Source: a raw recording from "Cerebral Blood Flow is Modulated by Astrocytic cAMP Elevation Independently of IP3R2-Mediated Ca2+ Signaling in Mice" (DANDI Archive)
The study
The authors ask whether a rise in cAMP in mouse cortical astrocytes, which wrap the brain's blood vessels, changes vessel diameter, and whether this needs calcium release through the IP3 receptor type 2. Blue light drives cAMP production in astrocytes expressing the bacterial enzyme bPAC.

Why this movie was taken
It is one of many recordings, made to compare bPAC mice with controls. This is a control mouse (C57BL/6j female, 11 weeks, ketamine-xylazine anaesthesia) given one 200 ms blue pulse at 18.9 to 19.1 s; an even flash then is light leaking into the camera. Somatosensory cortex is seen from above with a one-photon macroscope. Astrocytes carry Pink Flamindo, brighter when cAMP rises; vessels are dark and single cells are not resolved. Left: fluorescence, fixed contrast, gamma 0.7. Right: smoothed change from the first 18 s (mid-grey none, white +12%, black -12%). The clip runs 0 to 119.2 s, 150 frames 0.8 s apart, each averaging four raw frames; it is an excerpt (raw frames 231-830 of 1600). Motion and bleaching are not corrected; blood volume, movement and bleaching also alter brightness. Scale not recorded; the view may be rotated or mirrored.

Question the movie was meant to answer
In a control mouse, does cortical Pink Flamindo brightness or the appearance of the vessels change after a brief blue-light pulse, and if so, when and where?

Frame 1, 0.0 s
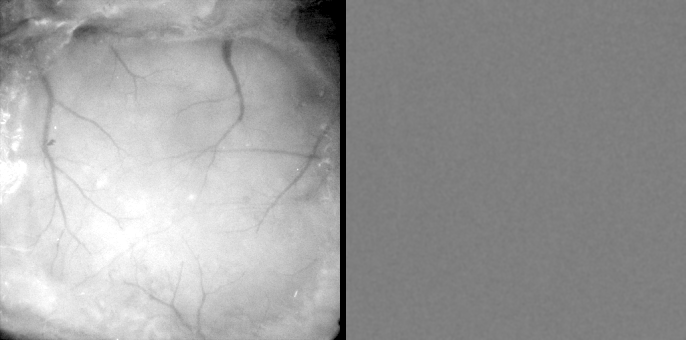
The somatosensory cortex lies under the window as a sheet of astrocytes whose Pink Flamindo glow merges into a continuous haze, because single cells are not resolved. Pial vessels branch across it as dark trees, since blood carries no indicator and its haemoglobin absorbs light; arteries and veins cannot be told apart safely here. From other work, astrocyte endfeet ensheathe vessels in the tissue, while smooth muscle and pericytes set their diameter. Noradrenaline and other signals acting through Gs-coupled receptors raise astrocytic cAMP, and astrocytes can release vasoactive messengers that relax or constrict the vessel wall.

The experiment asks whether astrocytic cAMP is one of the triggers for such a change. This control mouse presumably lacks bPAC, so the blue pulse should have no cyclase to drive; any response would point to light, heat, spontaneous activity or drift instead.

At present the cortex is at rest under ketamine-xylazine, well before the pulse. The change map is evenly mid-grey, with no vessel outlines or patches, so indicator brightness and blood volume sit close to their 18 s average. Uneven brightness across the cortex probably reflects expression, illumination and window clarity, and cannot be read as regional cAMP.

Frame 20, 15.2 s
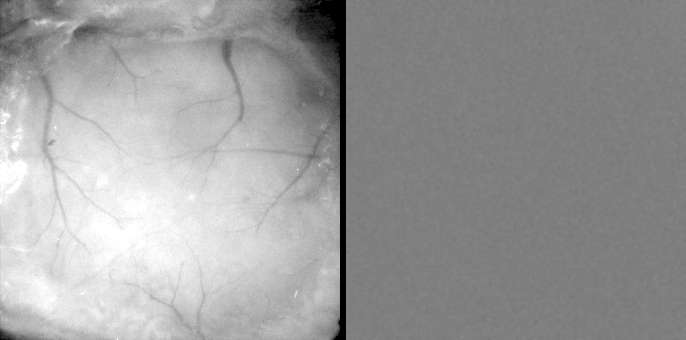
The cortex stays in a resting state up to about 4 s before the pulse, but its vessels are not perfectly still. Astrocytic Pink Flamindo brightness holds within about a quarter of a percent, with no patch of tissue brightening, so bulk cAMP is probably level. The pial trees keep the same branches and apparent widths, giving no sign of dilation or constriction large enough to resolve here.

The darkness of the vessels relative to nearby tissue does waver by about 0.1-0.25%, too little to catch the eye in the change map. Several separate trees darken together near 11 s and recover by about 14 s, which suggests a shared fluctuation in blood content. In other work, vasomotion at 0.05-0.25 Hz comes and goes in mouse cortex, is strongest in arterial walls and involves many vessels at once [PMC12361817]; this could be a weak example, though 15 s is too short to establish a rhythm.

Because this interval is itself most of the reference period, its flatness is partly built in, but it sets the size of spontaneous change against which the pulse must be judged.

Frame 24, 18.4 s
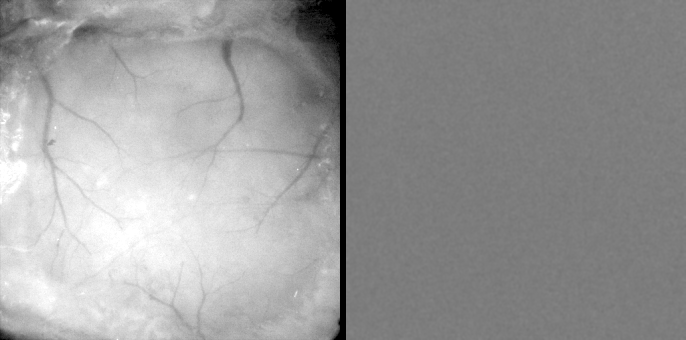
The cortex reaches the scheduled pulse still at rest: astrocytic Pink Flamindo stays close to its baseline brightness, and the pial trees keep their branches and apparent widths. The change map shows only fine grain, with no tissue patch or vessel outline. The faint overall dimming, about 0.25% below reference, is near the size of flicker between neighbouring frames, so it is not evidence of falling cAMP or rising blood volume. Brightness has nevertheless sat slightly low since about 12 s, as the start of slow bleaching would produce.

The pulse is due at 18.9 s, about half a second after this label. No even flash is visible, so if this averaged frame already overlaps the pulse, the light leak is too weak to see. Either way, there has been almost no time for a tissue response: in other work, cAMP accumulation and vessel-wall reactions generally unfold over seconds. This near-flatness therefore says nothing yet about the effect of light, but any later drift downward should be judged against a decline that may have begun before it.

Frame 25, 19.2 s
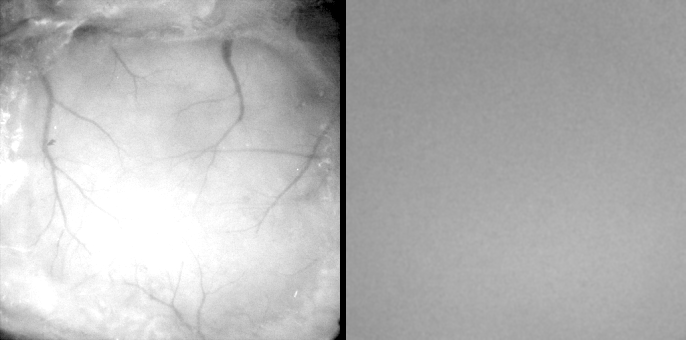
The blue pulse has now reached the cortex, but this sudden brightening is almost certainly leaked pulse light rather than an astrocytic response. The change map rises in one 0.8 s step by about 3.5% on average, from roughly 2% near one margin to 5% on the opposite side, as a smooth gradient that ignores the vascular tree. A cAMP signal would need cyclase activity and accumulation, which in other work takes seconds, and this mouse presumably has no bPAC to start it. Two other control mice given the same pulse show a flash of similar size. Pulse-excited tissue autofluorescence may add to the leak; direct action on the indicator is less likely, since blue light alone hardly raised Pink Flamindo fluorescence in cultured cells [PMC5544736], and photoactivation should outlast the flash.

The pial vessels keep their apparent widths where they can be followed; fine branches over the brightest cortex are lost to display saturation, not constriction. The visible flash also indicates that the 18.4 s frame preceded the pulse. The test is whether brightness returns to baseline once the light is off.

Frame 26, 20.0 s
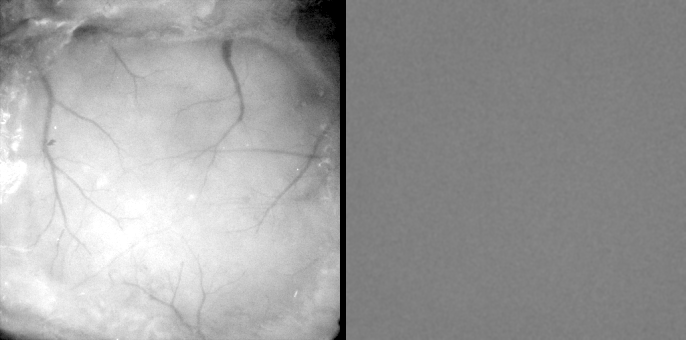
With the blue light off, the astrocytes are back close to resting Pink Flamindo brightness: more than nine-tenths of the rise seen at 19.2 s has gone within one 0.8 s step, and the change map again looks mid-grey. A remainder of about 0.3% above the level just before the pulse has the same smooth spread as the flash, so it is probably the tail of the leak or a brief light-induced glow. A real cAMP rise would not collapse this fast: in a bPAC mouse from the same series, given the same pulse, the indicator goes on climbing for several seconds after the flash and takes more than 30 s to decline. The collapse therefore supports the leaked-light reading and argues against lasting photoactivation, although photoactivation that reverses within a second would look the same.

The fine pial branches over the brightest cortex are visible again along their earlier paths, confirming that saturation had hidden them. No vessel outline appears in the change map, so there is no sign yet of dilation, constriction or altered blood volume. Less than a second after the pulse, that is too early to exclude a response; any slower effect of light or heat on astrocytes or vessel walls would have to emerge from this restored baseline.

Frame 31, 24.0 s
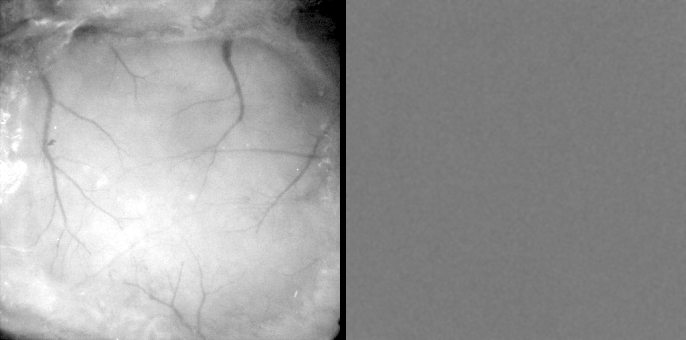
About five seconds after the pulse, the cortex shows no clear response: astrocytic Pink Flamindo stays close to baseline, and no patch or vessel outline emerges in the change map. The map has perhaps darkened slightly and evenly, by well under 1%, which is barely beyond flicker. A cAMP rise would brighten the indicator, so this gives no sign of astrocytic cAMP production. If the dimming is real and continues, a small rise in blood volume absorbing more light, bleaching or lamp drift could each explain it.

The pial trees keep their branches and apparent widths. This matters because, in other work, intense blue light alone has relaxed arteriolar smooth muscle and dilated vessels within seconds in mice without any light-sensitive protein. Nothing that large is resolved here after one 200 ms pulse, although small dilations could be missed, and slower cAMP or vascular responses still have time to appear.

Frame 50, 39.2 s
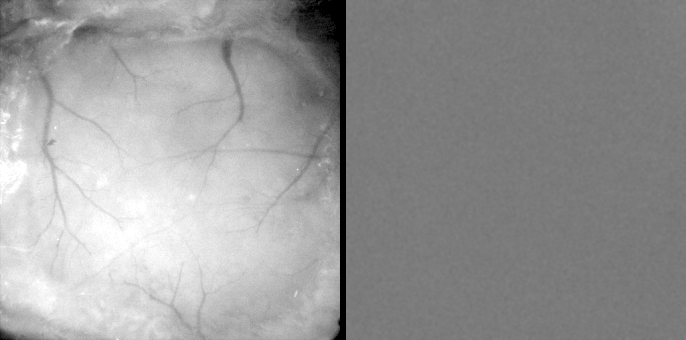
About 20 s after the pulse, the cortex still shows no sustained response. Astrocytic Pink Flamindo is about 0.45% below reference with no patch of tissue brightening, so the light has not set off a detectable bulk cAMP rise. In a bPAC mouse from the same series, the same pulse has raised the indicator by about 6% within 5 s and holds it near 4% now, so this silence fits a mouse presumed to lack the cyclase. The dimming suspected at 24.0 s eased around 33 s and has since returned to the same level, which argues against rapid bleaching.

Several pial vessels pale together between about 30 and 35 s: the largest trunk by up to about 0.4% relative to nearby tissue, the trunk on the opposite side almost as much, and the vessel near the far margin more weakly. The outline has gone by 36 s. Vessels in separate trees paling together suggests a shared fall in blood content or slight constriction. The cortex does not measurably move, so displacement is an unlikely cause, and vessel widths stay the same within 2%. Although this follows the pulse by over 10 s, three other control recordings show no such episode at that time, so it is probably spontaneous rather than light-driven.

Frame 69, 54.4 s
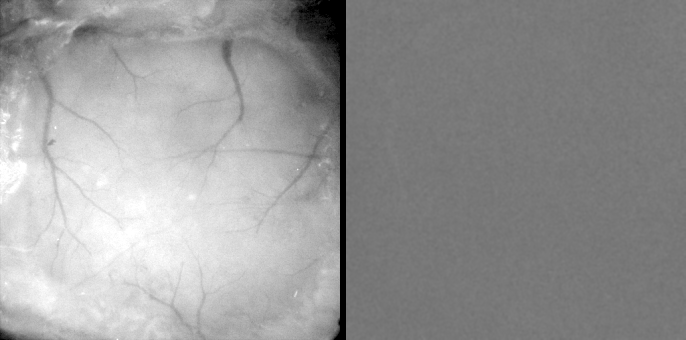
The cortex passes through a second episode of shared vascular paling and is quiet again by about 35 s after the pulse, with no delayed cAMP rise. From 46 to 48 s both large trunks pale by about 0.4-0.5% relative to nearby tissue, side branches of one trunk become visible, and small vessels at a third margin join weakly. The outline fades by about 49 s, after which the opposite trunk turns slightly darker than its resting level; only a trace along it, no larger than its usual wavering, remains now. Tissue between the vessels also lightens, from about -0.7% at 45 s to -0.1% at 48 s, before dimming again.

Vessels and tissue lightening together fits a brief fall in blood content, because less haemoglobin absorbs light; in widefield imaging such changes are well known to alter fluorescence [PMC12119086]. The cortex does not measurably move and vessel widths hold within about 2%, so movement explains it poorly, though very small constrictions could be hidden by the blur. Its return so long after the pulse points to spontaneous fluctuation.

Pink Flamindo is now about 0.7% below reference, the opposite of what bPAC-driven cAMP would produce.

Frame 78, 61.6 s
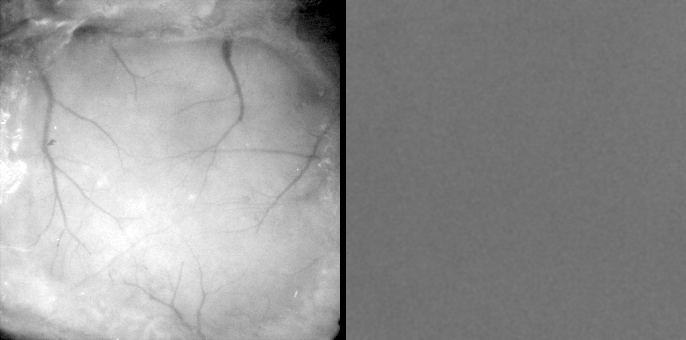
The cortex remains essentially at rest about 42 s after the pulse, with no delayed rise in astrocytic cAMP. Pink Flamindo brightness is instead drifting downward: it has fallen from about 0.7% below reference at 54.4 s to about 1.2% below now. Flicker accounts for part of the last step, but the decline over the past ten seconds is larger than flicker and runs opposite to what bPAC-driven cAMP would produce.

Slow bleaching explains it most simply, because three other control recordings decline at a similar pace. Lamp drift or a small rise in blood volume could contribute, but the latter would probably mark the vessels or patches of tissue more strongly, and neither stands out. A fall in resting cAMP cannot be excluded by brightness alone.

The pial trees keep their apparent widths, and the trace along one trunk at 54.4 s is no longer evident. That supports a passing fluctuation in blood content rather than lasting constriction.

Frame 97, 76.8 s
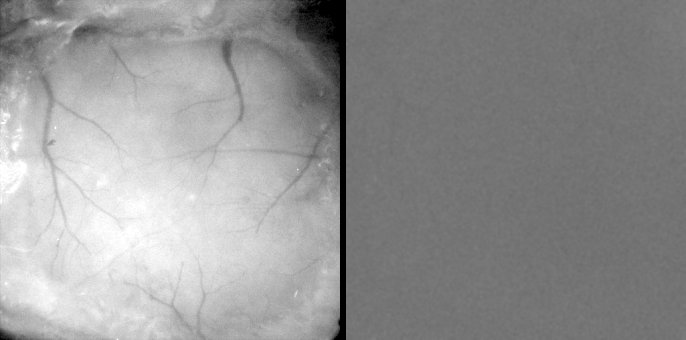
The cortex stays at rest through about 58 s after the pulse. Astrocytic Pink Flamindo has settled about 1.0-1.3% below reference: the decline seen by 61.6 s pauses, with the map lightening a little by 64.0 s, darkening by 66.4 s and lightening again by 76.8 s, each change about 0.1-0.3%. Because the whole field shifts together and reverses within seconds, lamp or camera flicker or shared blood-volume changes are likelier causes than astrocytic cAMP rising and falling in step. The lower level beneath the flicker remains, as slow bleaching would leave it.

The pial trees keep their branches and apparent widths, and no clear vessel outline returns; the weak wavering of vessel darkness is no larger than before the pulse. There is thus no sign of sustained dilation or constriction. With the pulse nearly a minute past, a delayed bulk cAMP or vascular response to light or heat looks increasingly unlikely. Small endfoot signals or diameter changes below this resolution remain possible.

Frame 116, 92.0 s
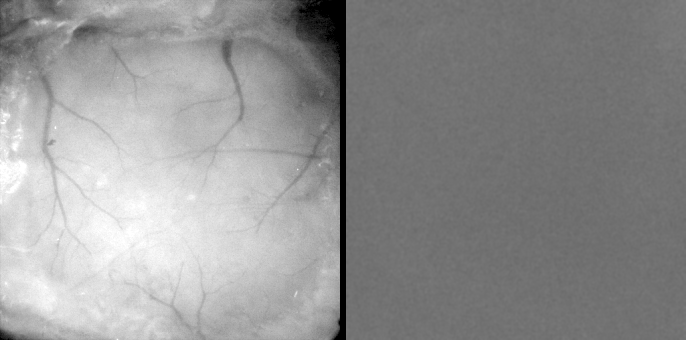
The cortex remains at rest about 73 s after the pulse. Astrocytic Pink Flamindo is about 1.3% below its reference level, having touched about 1.5% below near 88-90 s, and no patch of tissue brightens. There is therefore no sign of a late bulk cAMP rise, and the slow decline continues as gradual bleaching would make it.

The only local feature is a very faint pale trace along the long pial trunk near one edge of the window at 89.6 s, gone by 92.0 s. At about 0.15% relative to nearby tissue, it is no stronger than that vessel's wavering before the pulse, and the largest trunk on the other side does not join it. It therefore falls short of the shared paling near 32 and 47 s and needs no separate explanation. No vessel narrows visibly, so nothing here suggests a late light-driven vascular response.

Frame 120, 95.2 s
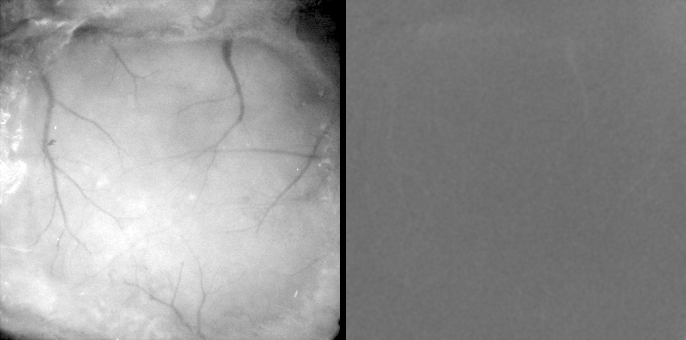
A passing fluctuation returns to the pial vessels about 76 s after the pulse, while the astrocytes remain quiet. The largest trunk matches its surroundings through 93.6 s, emerges as a trace at 94.4 s and is a faint pale line by 95.2 s, on average about 0.2% above nearby tissue and about 0.5% in its widest part. The vessel near the far margin pales by a similar average amount, and the trunk on the opposite side more weakly.

A slight drop in blood content or narrowing would absorb less light and make vessels paler, and spontaneous vasomotion could do this. A sideways shift of the cortex does occur at 95.2 s, but it is only about one-hundredth of the trunk's width, and no dark edge accompanies the pale line. The movement may therefore share a cause with the paling, such as a deep breath or brief arousal, rather than produce it. A small focus change remains possible.

The trunk is not visibly narrower, and Pink Flamindo, about 1.4% below reference, shows no patch of brightening across the parenchyma, so nothing indicates a delayed cAMP-driven response.

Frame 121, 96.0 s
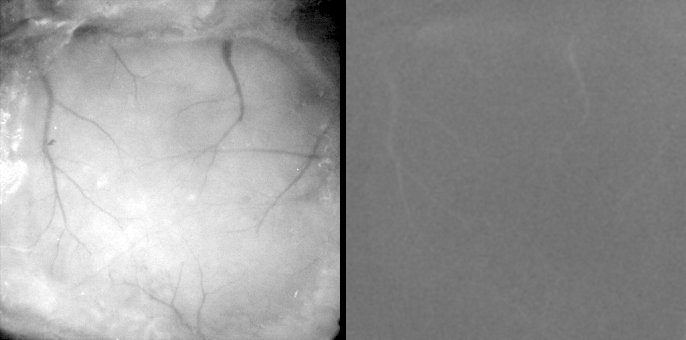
The pial vessels pale together more strongly now, about 77 s after the pulse. Between 95.2 and 96.0 s the line along the largest trunk brightens and lengthens into its lower bend. The trunk on the opposite side appears along much of its length with two of its side branches, and the vessel near the far margin shows too. Each is on average only about 0.3-0.5% above nearby tissue, and at most about 0.8% in the widest part.

The tissue between the vessels lightens as well, by about 0.55% in this one step, the largest change since the flash and about four times the usual flicker. Less blood in both vessels and parenchyma would explain this, as less haemoglobin then absorbs the light. A cAMP rise could brighten the tissue but should not make the vessels paler than it.

The straight branch crossing toward the far margin does not pale, which a uniform shift or loss of focus explains poorly. A brief fall in blood content, or slight constriction of some vessels, is therefore the better reading, perhaps from a spontaneous change in breathing, blood pressure or arousal under anaesthesia. No narrowing is resolved: the vessels lose about one-twentieth of their darkness at almost unchanged width, so a very small constriction could still be hidden by blur.

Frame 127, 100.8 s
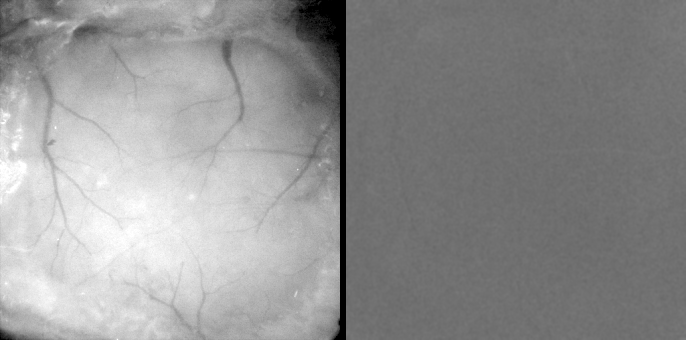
Most pial vessels recover quickly from their shared paling, about 80 s after the pulse, and the straight crossing branch changes after them. At 96.8 s both trunks and the vessel near the far margin are still pale; they fade from 97.6 s and match their surroundings by about 99 s, so the episode lasts roughly 4-5 s. The crossing branch, unchanged at 96.0 s, then pales by about 0.25%, peaking near 100 s, while the opposite trunk overshoots to about 0.2% darker than usual. Both are small, but the branch's change is several times its resting noise.

A delay of some 3 s suggests that the crossing branch belongs to a different class of vessel from the trunks, as if one set were arterial and the other venous and the disturbance passed from one to the other; vessel type is not known here. Movement explains it poorly, because the slight displacement at 95.2 s persists after the trunks have recovered. In other work, vasomotion appears in intermittent bouts shared by many vessels [PMC12361817], so the irregular recurrence, near 32, 47 and 96 s, does not exclude it; a breath or pressure change remains as likely.

Tissue brightness falls back to about 1.4% below reference by 100.8 s, with no patch. No cAMP rise or lasting diameter change follows.

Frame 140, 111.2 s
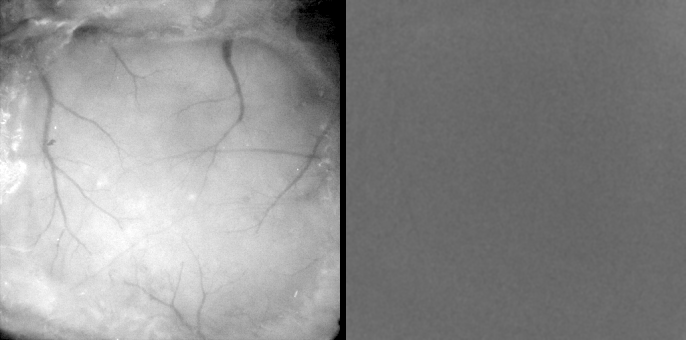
The cortex ends this interval about 92 s after the pulse with no light-linked vascular or cAMP response. Astrocytic Pink Flamindo wavers by a few tenths of a percent, slightly brighter at 104.0 and 109.6 s and dimmest at 111.2 s; these changes are shared by the whole tissue, so they fit flicker or small blood-volume changes better than cAMP changing in step everywhere.

Beneath the wavering, the slow decline has reached about 2% below reference. It is not perfectly uniform: the bright central cortex has lost about 2%, one window margin nearer 1.4% and the dark corner about 1%. Gradual bleaching of the indicator fits this best, since three other control recordings lose a similar amount by this time, and signal that is mostly camera offset would fade least. Lamp drift, a diffuse blood-volume rise or a fall in resting cAMP cannot be excluded.

The pale crossing branch seen at 100.8 s returns to its usual darkness by about 103 s, and the pial trees keep their apparent widths. No further episode of shared paling is evident here.

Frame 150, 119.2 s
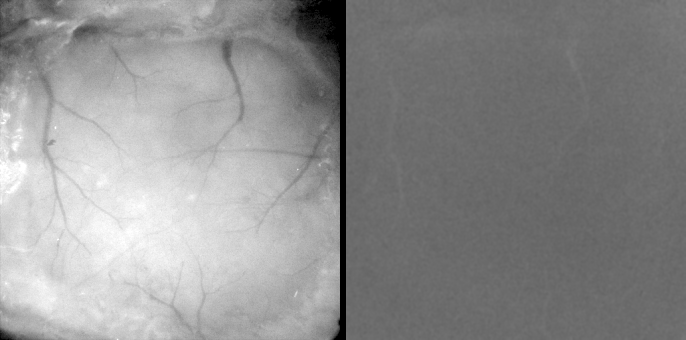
The pial vessels pale together once more as the clip ends, about 100 s after the pulse, while the astrocytes show no cAMP rise. The largest trunk gives only doubtful traces from 112.8 s, is clearer at 117.6 s, and by 119.2 s is pale down into its lower bend. The opposite trunk and one of its side branches are also pale, the trunks by about 0.3% relative to nearby tissue and up to about 0.6% in the widest part. As at 96.0 s, separate trees change together without dark flanks or resolved narrowing, and the straight crossing branch hardly shows. The cortex does not shift in step with the paling, so a shared, brief fall in blood content is the likeliest cause, probably spontaneous; slight constriction or a small focus change remains possible. The clip ends before any recovery.

Pink Flamindo is about 1.9% below its reference level, most in the bright central cortex and least toward the margins, with no patch of brightening. Across the clip, the pulse is followed by no sustained cAMP or diameter response, as expected without bPAC. The same pulse in a bPAC mouse raised the indicator by over 6%, so a bulk response of that size would have been plain; changes in single endfeet or small calibre shifts would be missed.

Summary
Cortical astrocytes carrying Pink Flamindo form a glowing sheet crossed by dark pial vessels, whose blood lacks indicator and absorbs light. In other work, Gs-coupled signals raise astrocytic cAMP, and astrocytic messengers can relax or constrict the smooth muscle and pericytes that set vessel diameter. This control mouse presumably lacks bPAC, so blue light should not engage that pathway.

The cortex rested from 0 to 18.4 s, with only weak shared wavering of vessel darkness. At 19.2 s brightness rose by about 3.5% on average (2-5% across the field) and was within about 0.3% of its earlier level at 20.0 s, too fast for cAMP accumulation and clearance, so it was almost certainly leaked light. No sustained or regional brightening followed. Brightness declined gradually to about 1.9% below reference by 119 s, most in the bright central cortex, probably from bleaching; three other control recordings fall by a similar amount. Several pial vessels in separate trees paled together by about 0.3-0.5% relative to tissue near 30-35, 46-48 and 94-98 s, and again from about 117 s, probably through brief falls in blood content. Their measured widths stayed within about 2-3%.

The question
No light-driven response is evident. Pink Flamindo brightness jumps only in the 19.2 s frame, across the whole field, and is nearly restored at 20.0 s. In a bPAC mouse of the same series the same pulse gives a rise of about 6.5% that lasts tens of seconds; nothing comparable occurs here or in the other controls. The vessel paling begins over 10 s after the pulse, recurs irregularly, is absent at that time in other control recordings and comes without resolved narrowing, so it is not clearly linked to light.

The movie answers clearly for a large, sustained bulk brightness rise, but only partly for vessels: small diameter changes and single-endfoot signals would be missed. One animal and one pulse cannot exclude weak effects.

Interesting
1. Separate pial trunks pale together for seconds, most clearly at 47 and 96 s, and at both times the tissue lightens by about half a percent. A breath, pressure or arousal change may briefly lower blood content. The cortex shifts by only about one-hundredth of a trunk width at 95.2 s and stays shifted after the vessels recover, so displacement is not the main cause. I am confident of the synchrony, less of the cause. Haemoglobin-absorption imaging with respiration and blood-pressure recording would test it.

2. The straight crossing branch does not pale with the trunks at 96.0 s but about 3 s later, peaking near 100 s, and a weaker delayed paling follows the 47 s episode. A second recording of this mouse also shows the branch lagging, by about 1.5 s. The branch and trunks may be of different vessel class, arterial and venous. Confidence is moderate for the delay, low for the identity. Vessel typing by flow direction, with diameter measurements on raw frames, would help.

3. Vessels that lack indicator could seem to pale simply because surrounding indicator bleaches. Between episodes, however, the trunks' darkness relative to tissue hardly drifts here (under about 0.1%), so bleaching does not explain the brief pale lines. Other control recordings drift by about 0.2%, so separate vessel and tissue traces, with no-pulse and indicator-free controls, are still needed to measure slow vascular change.

